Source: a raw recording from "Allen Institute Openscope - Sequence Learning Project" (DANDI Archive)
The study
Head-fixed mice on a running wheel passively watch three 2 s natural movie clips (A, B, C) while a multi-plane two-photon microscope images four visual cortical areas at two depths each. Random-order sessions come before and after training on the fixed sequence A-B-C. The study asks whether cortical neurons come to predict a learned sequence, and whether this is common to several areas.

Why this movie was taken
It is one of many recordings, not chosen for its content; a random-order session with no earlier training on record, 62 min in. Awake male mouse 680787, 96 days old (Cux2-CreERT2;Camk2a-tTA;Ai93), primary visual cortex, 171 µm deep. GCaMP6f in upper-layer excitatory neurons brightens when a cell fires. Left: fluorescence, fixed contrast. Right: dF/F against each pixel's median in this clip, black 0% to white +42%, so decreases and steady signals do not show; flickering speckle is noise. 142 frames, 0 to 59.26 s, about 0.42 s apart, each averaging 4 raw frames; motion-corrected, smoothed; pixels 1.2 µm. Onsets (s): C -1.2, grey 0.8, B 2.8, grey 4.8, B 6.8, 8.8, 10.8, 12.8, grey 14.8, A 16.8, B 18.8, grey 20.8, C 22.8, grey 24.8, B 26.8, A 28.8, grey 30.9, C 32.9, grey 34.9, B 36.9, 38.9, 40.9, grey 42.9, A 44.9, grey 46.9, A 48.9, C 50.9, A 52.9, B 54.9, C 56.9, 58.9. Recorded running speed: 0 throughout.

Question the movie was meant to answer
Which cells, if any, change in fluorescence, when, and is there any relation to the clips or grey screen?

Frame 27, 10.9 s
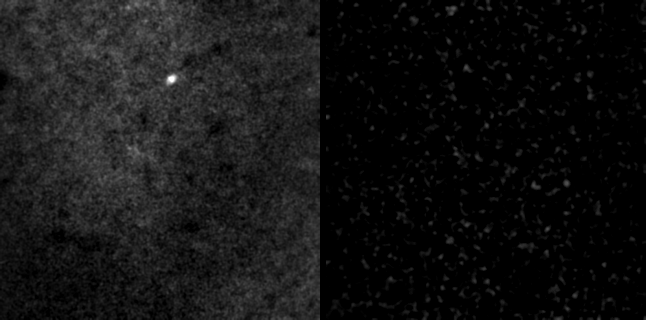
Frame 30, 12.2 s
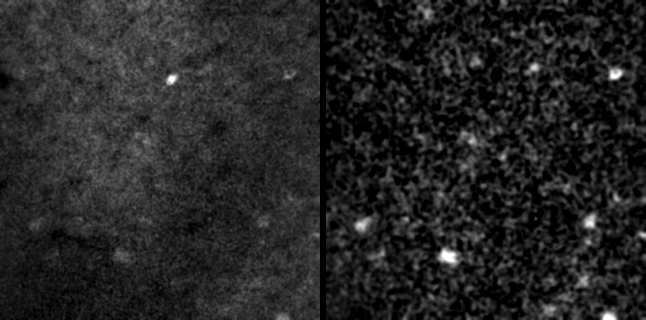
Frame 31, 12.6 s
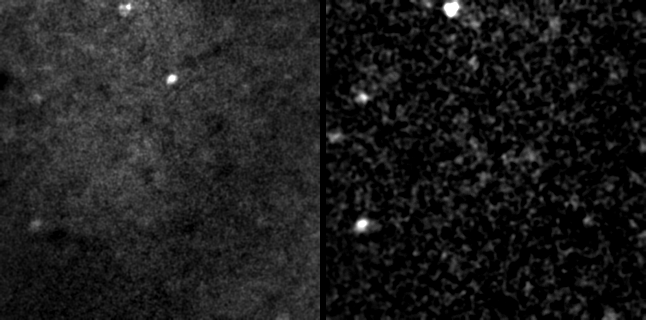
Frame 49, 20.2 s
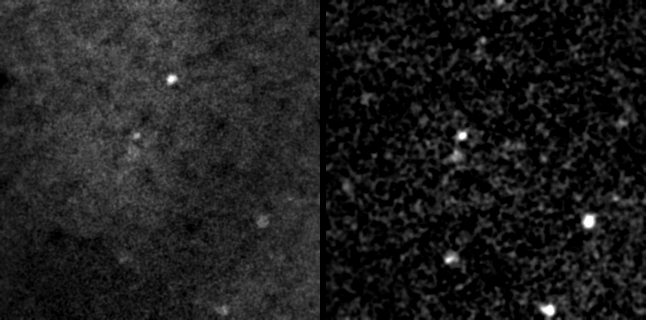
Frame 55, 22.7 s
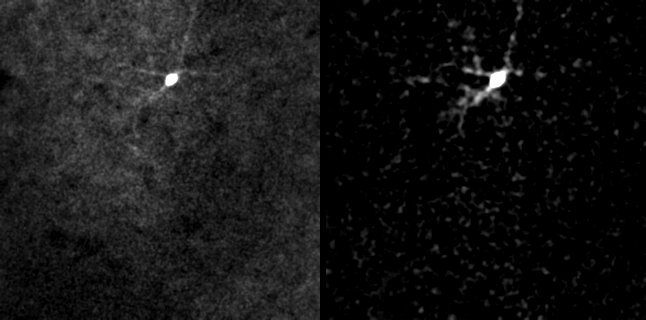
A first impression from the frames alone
A left-edge neuron fires at the end of A, B and C: possible clip-invariant elapsed-time or boundary signal. Seen: what looks like the same left-edge soma is lit near the end of B (12.6 s, still weakly up at 13.4 s), 1.7 s into A (18.5 s, intense), 1.8 s into B (fading at 21.9 s) and at the end of C (fading at 25.2 s). Every rise falls about 1.7-2 s after a clip began, although the content differs. The notes only called it non-specific. Inference: clip order is random but the 2 s timing is regular, so the cell could signal elapsed time or an expected change. A low-level feature shared by the three clip endings, slow drive, or chance is also possible. It is not seen doing this in the second half, so it may have been active only in a limited window. The count is small and the cell was picked after the fact.

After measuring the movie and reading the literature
Edge V1 cell often fires late in clips
One mouse visual-cortex cell brightened near the end of 7 of 20 short film clips and 0 of 9 grey screens in one minute, but it skipped most clips, so we cannot tell a timing signal from a response to what those clips show near their end.

Not testable here, and needed: the last frames of each clip, clips of altered length, and the rest of the session. The cause therefore stays open.

Seen: one soma at the left edge of one V1 field brightens late in 7 of 20 complete clips (A 3/5, B 3/11, C 1/4) and in 0 of 9 grey screens. It sits at a fixed place in a field that moves at most 0.15 pixel. The rises are at 12.6, 14.7 (weak), 18.5, 20.6, 24.0, 30.7 (weak) and 46.65 s. Some frames the first reader used (13.4, 21.9, 25.2 s) are calcium decay after the clip ended, and the cell is not confined to the first half.

Is the late timing more than chance? Probably, but not securely. Among 52 ROIs, shuffled in time, the familywise p is 0.005-0.021 at one threshold and 0.14-0.72 at another. My first single-threshold value, 0.12, understated this dependence. With the loosest threshold one rise falls early in a B clip.

Does it tell time? The evidence is against it without excluding it. Grey also lasts 2 s, yet the cell was silent at all nine grey endings, though 7/20 against 0/9 is only p 0.066. The C response begins at 1.2-1.6 s, those in A and B at 1.7-1.9 s, as content would give. A transition response would need time labels wrong by one averaged frame; six of seven rises would then follow the boundary and C would not.

The inferred account is content. Other cells in the field place 53% of their rises in the late part of clips, which is 32% of the time, and several answer B only, in 6-7 of 11 trials. That bias does not explain everything: matching this cell's late events in all three clips has probability 0.007-0.058 per cell. With 5-7 cells active enough to qualify, such a cell somewhere in the field is unsurprising to moderately unlikely. Missing 13 of 20 clips also requires unreliable responses. None of five other movies has a similar ROI, but they show other fields or animals.

The closest paper, PMC8397750, describes sparse, precise, stochastic V1 episodes to natural movies; PMC10619982 finds several movie-fields per visual cell. Pre-change activity in untrained visual cortex is known too, in grey gaps (PMC13496207; PMC10849505). What would be new, one timing across unrelated clips, is not established. The record does not report it and no source paper was found. Averaging blurs timing, and the 59 s excerpt, about 1.4% of the session, could make a sparse cell look selective.

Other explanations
1. Elapsed time or anticipation of the change, regardless of content: about 10%. For: tight A and B phase; late preference survives ROI correction at some settings. Against: 0 of 9 grey endings although grey also lasts 2 s; 13 of 20 clips missed; C earlier. The grey contrast is itself borderline (p 0.066), so a clock with a clip requirement is not excluded.
2. Response triggered by the transition: about 8%. Needs a time-label error. Moving labels by +0.42 s (one averaged frame) places six of seven rises 0.11-0.33 s after the boundary, but leaves C at +1.58 s. Whether labels mark the start or centre of the averaged frames is not stated, so this is weakened, not excluded.
3. Spontaneous bursts aligned by chance: about 10%. For: five of seven rises in about 12 s; familywise p reaches 0.72 at z>4.5. Against: p 0.005-0.12 at z>3.5-4.
4. Motion, border, neuropil or display artefact: below 2%. Against: fixed centroid, shift <=0.15 px, seen in raw fluorescence, no global brightening at the peaks.

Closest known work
Nearest: PMC8397750 (passages opened): mouse V1 L2/3 cells answer a repeated natural movie with sparse, time-precise but stochastic episodes. Same: sparse, unreliable, time-locked firing. Differs: one movie, no comparison across clips.

PMC10619982 (passages opened): 97% of thalamo-cortical visual cells are movie-tuned, visual cells having more than 5 movie-fields each. Same: one cell answering several segments is expected. Differs: a single movie, not two-photon imaging of short clips.

PMC13496207 (passages opened): pre-stimulus ramping in L2/3 of medial visual and parietal cortex of naive passive mice, explained by intrinsic timing and not prediction. Differs: ramps in grey gaps; here bursts during clips and 0 of 9 grey.

PMC10849505 (passages opened): V1 L2/3 cells ramp towards the end of the grey gap, already at baseline. Differs: in grey, with gratings in ordered sequences.

What would be left as new: similar late timing in three unrelated clips with no response in grey, seen in one cell and not established.

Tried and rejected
- Border motion, two different cells, global brightening: rejected.
- Confinement to the first half: rejected (46.65 s).
- Shared ensemble event: mostly different cells accompany the rises.
- End-of-clip cells in other movies: none in five.
- My own single-threshold conclusion that chance is an easy account (familywise p 0.12): not robust; other thresholds give 0.005-0.72.
- Averaging and excerpting: averaging four raw frames blurs timing to 0.42 s and could shift A and B rises across the boundary, but cannot create a compact soma. The 59 s excerpt is about 1.4% of the session and leaves 4-11 trials per clip, so an apparent preference could vanish in the rest.
- Running is 0 throughout; pupil and arousal not available.

